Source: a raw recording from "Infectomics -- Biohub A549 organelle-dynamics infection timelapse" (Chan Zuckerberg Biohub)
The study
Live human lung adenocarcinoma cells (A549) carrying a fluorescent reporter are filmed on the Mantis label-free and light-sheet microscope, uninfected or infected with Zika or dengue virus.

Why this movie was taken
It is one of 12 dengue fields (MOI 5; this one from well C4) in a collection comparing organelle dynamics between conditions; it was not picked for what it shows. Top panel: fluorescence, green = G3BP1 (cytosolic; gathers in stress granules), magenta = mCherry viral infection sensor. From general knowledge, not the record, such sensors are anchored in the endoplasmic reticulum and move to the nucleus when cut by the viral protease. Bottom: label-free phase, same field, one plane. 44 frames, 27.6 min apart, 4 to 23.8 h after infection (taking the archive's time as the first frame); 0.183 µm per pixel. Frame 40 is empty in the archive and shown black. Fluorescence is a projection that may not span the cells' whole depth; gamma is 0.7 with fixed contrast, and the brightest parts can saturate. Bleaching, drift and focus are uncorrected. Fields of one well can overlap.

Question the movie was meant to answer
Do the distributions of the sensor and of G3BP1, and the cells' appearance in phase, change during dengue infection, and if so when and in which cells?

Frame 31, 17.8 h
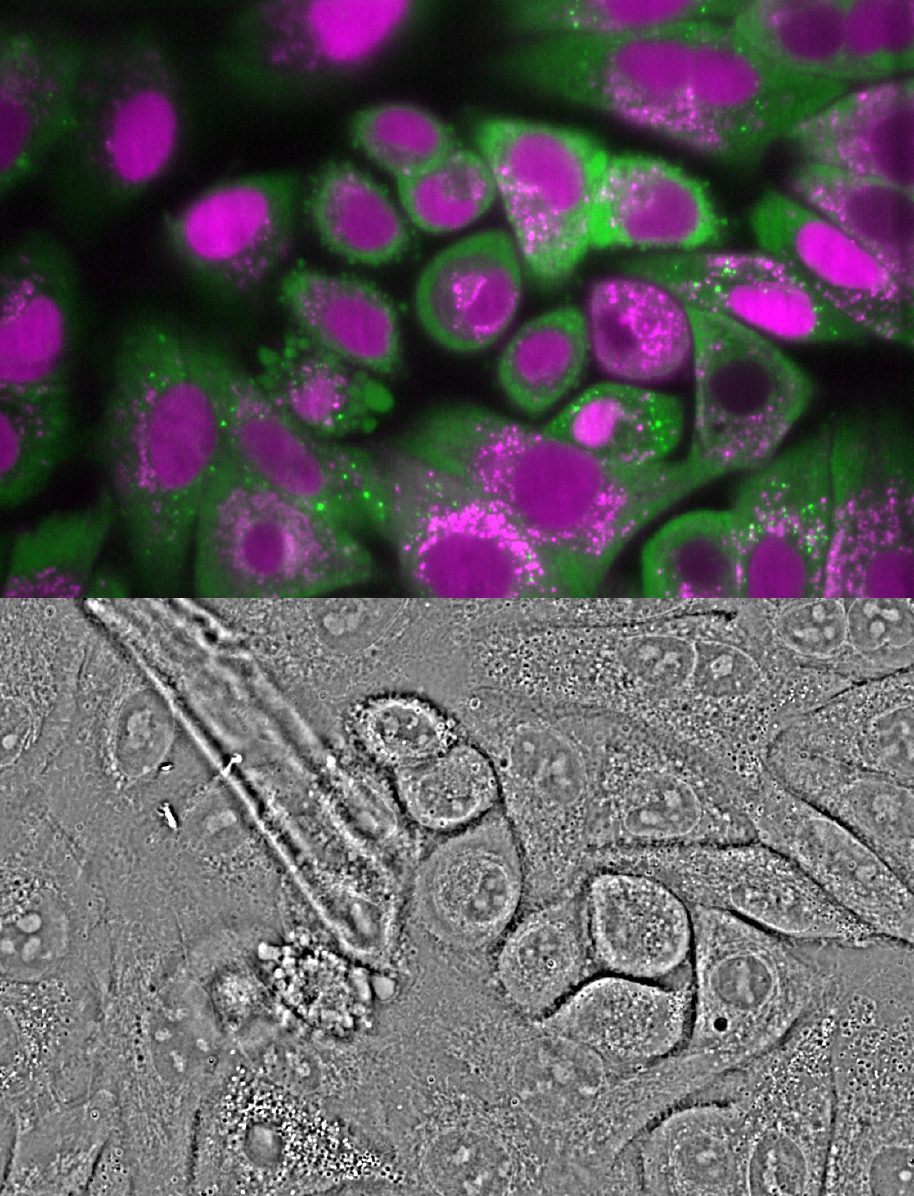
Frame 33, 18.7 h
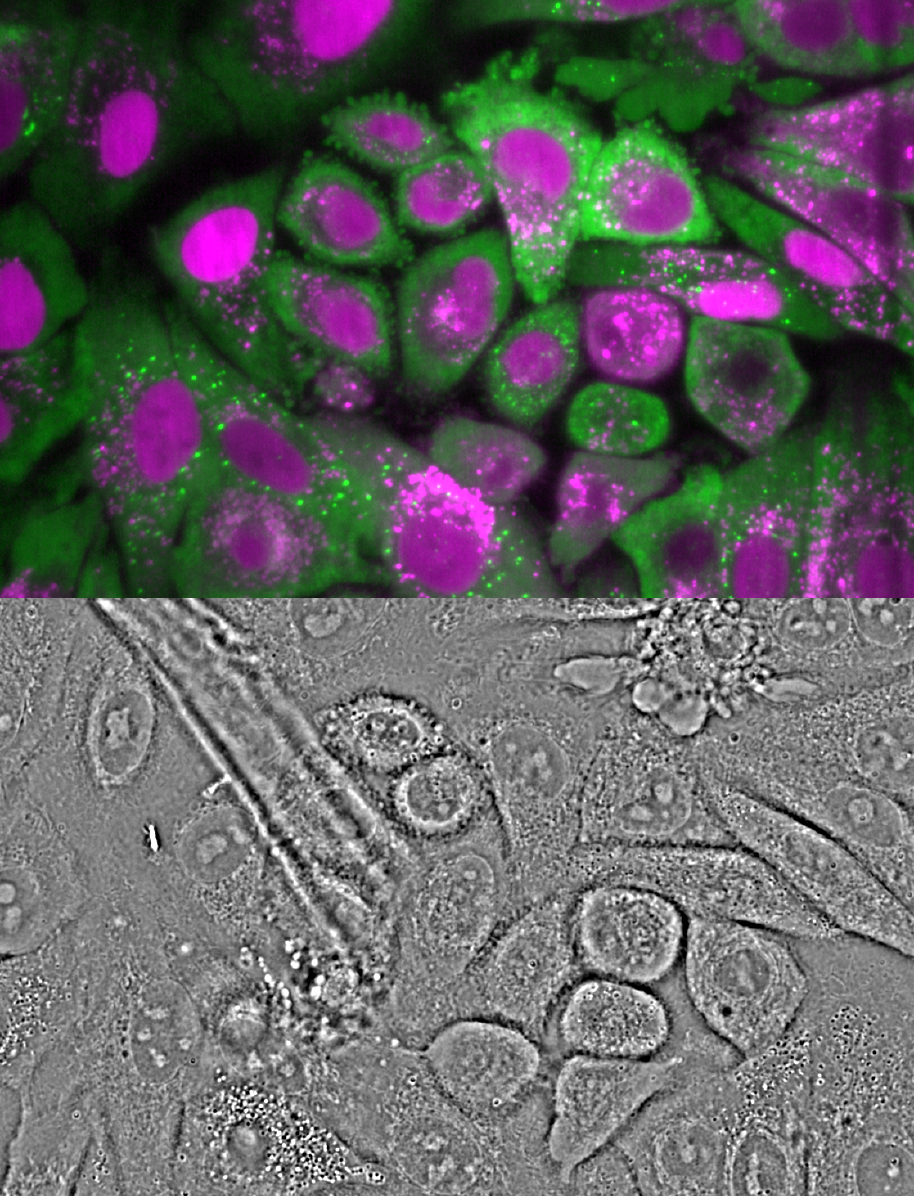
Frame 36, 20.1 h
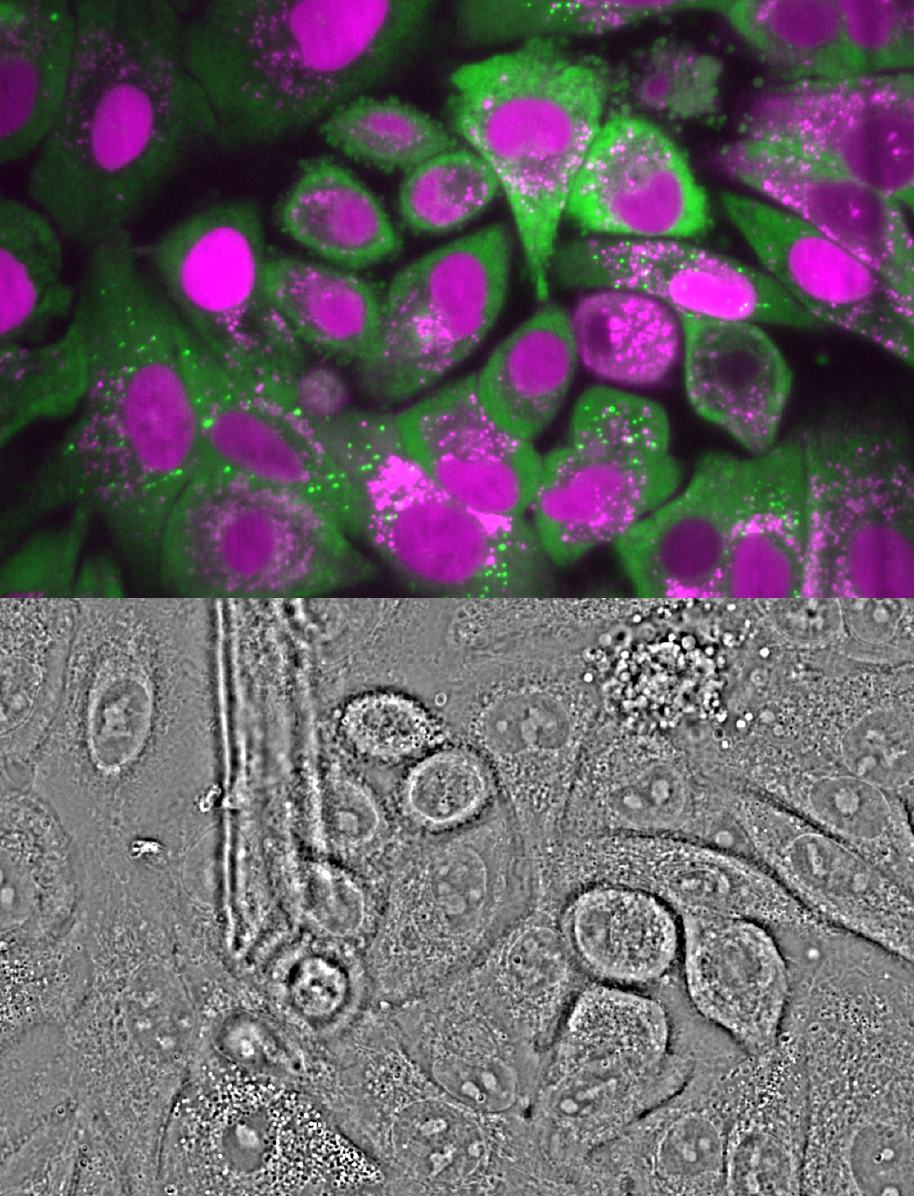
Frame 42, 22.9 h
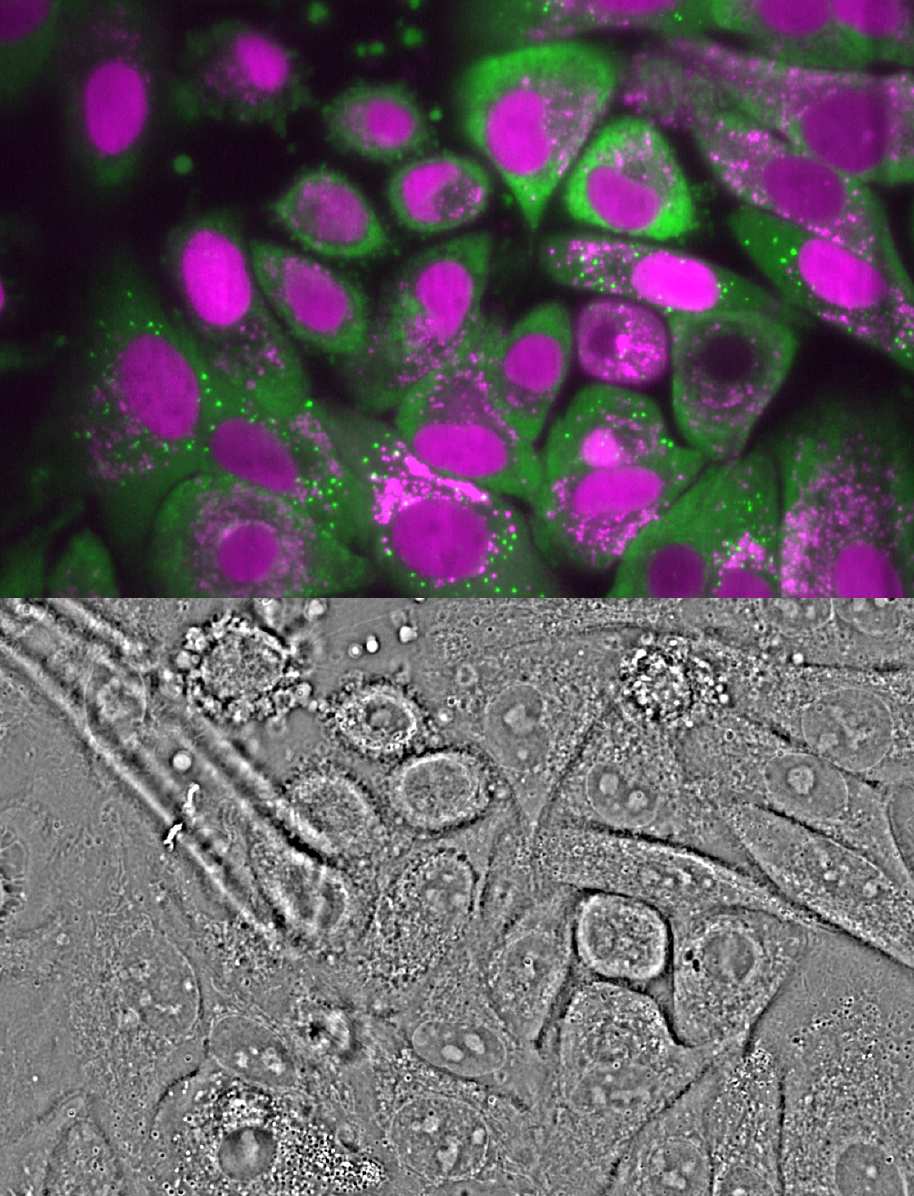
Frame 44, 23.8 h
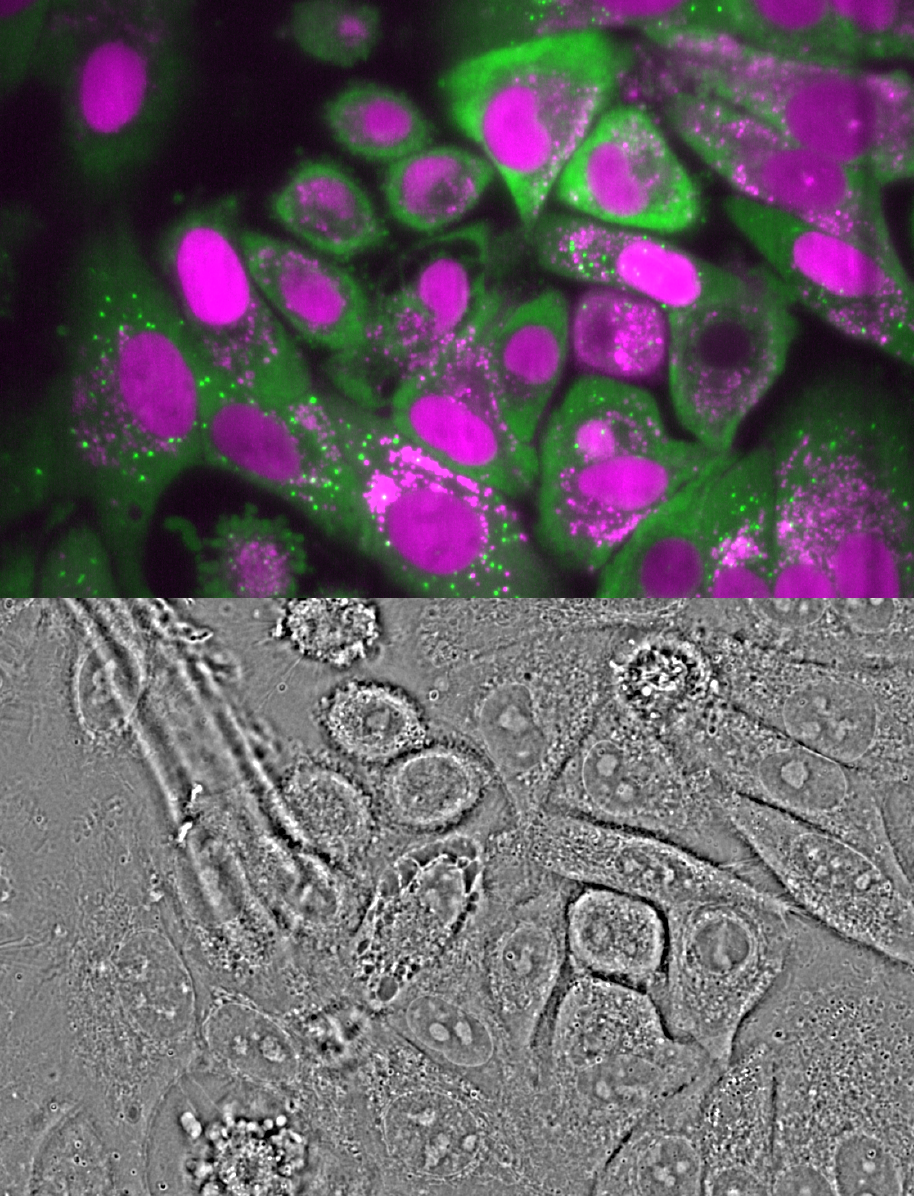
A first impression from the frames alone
Unequal division: one daughter is larger, keeps most of the sensor puncta and later vacuolates. Seen: the mother's sensor puncta sit on one side of its nucleus for hours and stay grouped there in mitosis (16.9 h). At 17.4 h one daughter is clearly larger and holds most puncta; the other is small with few. The fates then differ: the small one shows many G3BP1 dots first (about 18.3 h) and smooths, while the large one shows dots around 20.6 h, then fills with peripheral vacuoles and a narrowing nucleus (22.9 to 23.8 h). Its sister shows no vacuoles. Established: organelles clustered at one pole can be split unequally. Inference: if the puncta are lysosomes or remodelled ER carrying viral material, the daughters may inherit different viral or stress loads. The notes treat the daughters separately and do not link size, puncta and fate. This is one division, and out-of-plane depth could exaggerate the size difference.

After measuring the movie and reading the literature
Lopsided division, but uninfected cells do it too
In a dengue-infected well one cell split into a larger daughter with about five-sixths of its bright sensor dots and a smaller one with few, and only the larger later filled with vacuoles; but 2 of 9 uninfected divisions were lopsided in the same way, and one dengue-well cell that was not seen to divide vacuolated similarly.

What cannot be tested comes first: no stain identifies the puncta, no full-depth volumes are available, and sister timing was measured in one pair only. The claim that inheritance sets fate therefore rests on 1 division, and the available checks went against it.

The description itself holds. A large oval cell keeps its mCherry-sensor puncta left of its nucleus from 4.0 h, and they stay mostly there as it rounds up at 16.9 h. At 17.4 h its daughters have projected areas of about 300 and 200 µm², and the larger holds about five-sixths of the puncta signal. A leaky automatic outline gave a smaller imbalance and was discarded. The small daughter then shows one burst of fine G3BP1 dots at 17.8-19.6 h, the large one a shorter burst at 20.6-21 h. The larger ends with a 1.36-fold brighter nuclear sensor, having started with more sensor, and fills with peripheral vacuoles from 22.9 h.

Three checks weigh against inherited load. First, uninfected cells also divide unequally: a puncta share of at least 0.69 in 5 of 9 uninfected and 5 of 14 dengue-well divisions; lopsided in size as well in 2 of 9 and 2 of 14. The ellipses were drawn by eye, and four of the five high uninfected shares come from one field. Second, 1 cell in another dengue field, not seen to divide, goes through granules, their loss and similar vacuoles. Third, 0 of the 4 other unequal dengue pairs were noticed to vacuolate, some followed for only 5-7 h. Against my reading, the focal pair has the highest puncta share of the 14 dengue divisions and its sisters do diverge.

The best account is ordinary geometric partition of a one-sided cluster plus independent variation in the G3BP1 pulse and vacuolation, about 75%. Inherited load is left at about 12%. Cause and mechanism are untested.

Projection could exaggerate the size ratio and hide puncta outside the imaged depth; half-hour sampling blurs pulse lengths; clipping of the brightest puncta would lower rather than raise the imbalance. None readily gives a six-frame, 5-6-fold puncta difference.

The record has no paper. The nearest result opened is unequal lysosome inheritance in human neural stem cells (PMC8836802). What is left as new is one example in a dengue-well cell. The order granules, dissolution, vacuoles, in 2 dengue-well cells and noticed in none in two uninfected fields, is a lead, not a finding.

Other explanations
(1) Unequal inheritance of viral or stress load sets granule timing and vacuolation (about 12%, untested: no lysosome, dsRNA or NS3 stain, no volumes). For: in 1 of 1 pair the puncta-rich daughter ends with more nuclear sensor (1.36:1) and alone vacuolates. Against: similar puncta without infection; similar vacuolation in a cell not seen to divide; 0 of 4 other unequal dengue pairs; the puncta-poor sister made granules first; the brighter nucleus may only reflect more inherited sensor (mean 1.28:1 at frame 30). (2) Size rather than puncta sets timing (about 8%): inseparable in one pair. (3) Projection depth or focus produces the whole effect (about 5%): it may exaggerate size, but a 5-6-fold puncta imbalance lasts six frames and neighbours' dots stay sharp. The cause of vacuolation is a separate question: local damage or osmotic swelling unrelated to virus is not excluded; 2 vacuolating cells in dengue fields against 0 noticed in 2 uninfected fields is too few to decide.

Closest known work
Nearest opened: PMC8836802 (passages): lysosomes unequally inherited in mitosis of human neural stem cells, correlated with Notch activity. Same: uneven vesicle inheritance between human sisters. Differs: uninfected stem cells, identified lysosomes, a fate correlation. Left as new: only a single example in a dengue-well A549 cell with unidentified puncta. PMC13288479 (passages opened): West Nile and Zika replication vesicles cluster on one side of the nucleus in A549 by about 24-30 h; differs: fixed cells, late, no inheritance in the passages read. PMC9640912 (opened; no match for division, daughter, puncta, vacuol or mitosis): live dengue protease reporter. Abstracts only: PMC12322191, PMC12706016 (unequal mitochondria and sister fate), PMC7619237 (interphase shape sets mitotic asymmetry), PMC6971992 (Zika and ER), paraptosis reviews PMC11546839 and PMC11533606 (ER-derived vacuolation). Recalled, not opened: stress granules cycling on and off in hepatitis C infection.

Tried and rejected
Not run: puncta identity, full-depth volumes, a blinded exhaustive survey, sister-by-sister G3BP1 timing in the other pairs; Zika and other dengue fields. Automatic outlines over 21 divisions leaked into neighbours and were replaced by hand-drawn ellipses; one edge-cut division was dropped, another was not outlined. Ellipses were unblinded and not exhaustive, so the higher uninfected share is not claimed as a difference; only the lack of a dengue excess is used. Bright nuclei contaminate puncta totals in 3 dengue pairs (main frame 14, field_C_4_002000 frame 29, field_C_4_000001 frame 19); without them 4 of 11 dengue pairs have share >=0.69. Of the 5 high uninfected shares, 4 come from one field (field_B_4_001000) and 1 from the other, in one well. In 1 uninfected pair the smaller-area sister held most puncta, so puncta do not always follow size. Low-threshold G3BP1 counts failed on visible dots, so contrast percentiles were used.

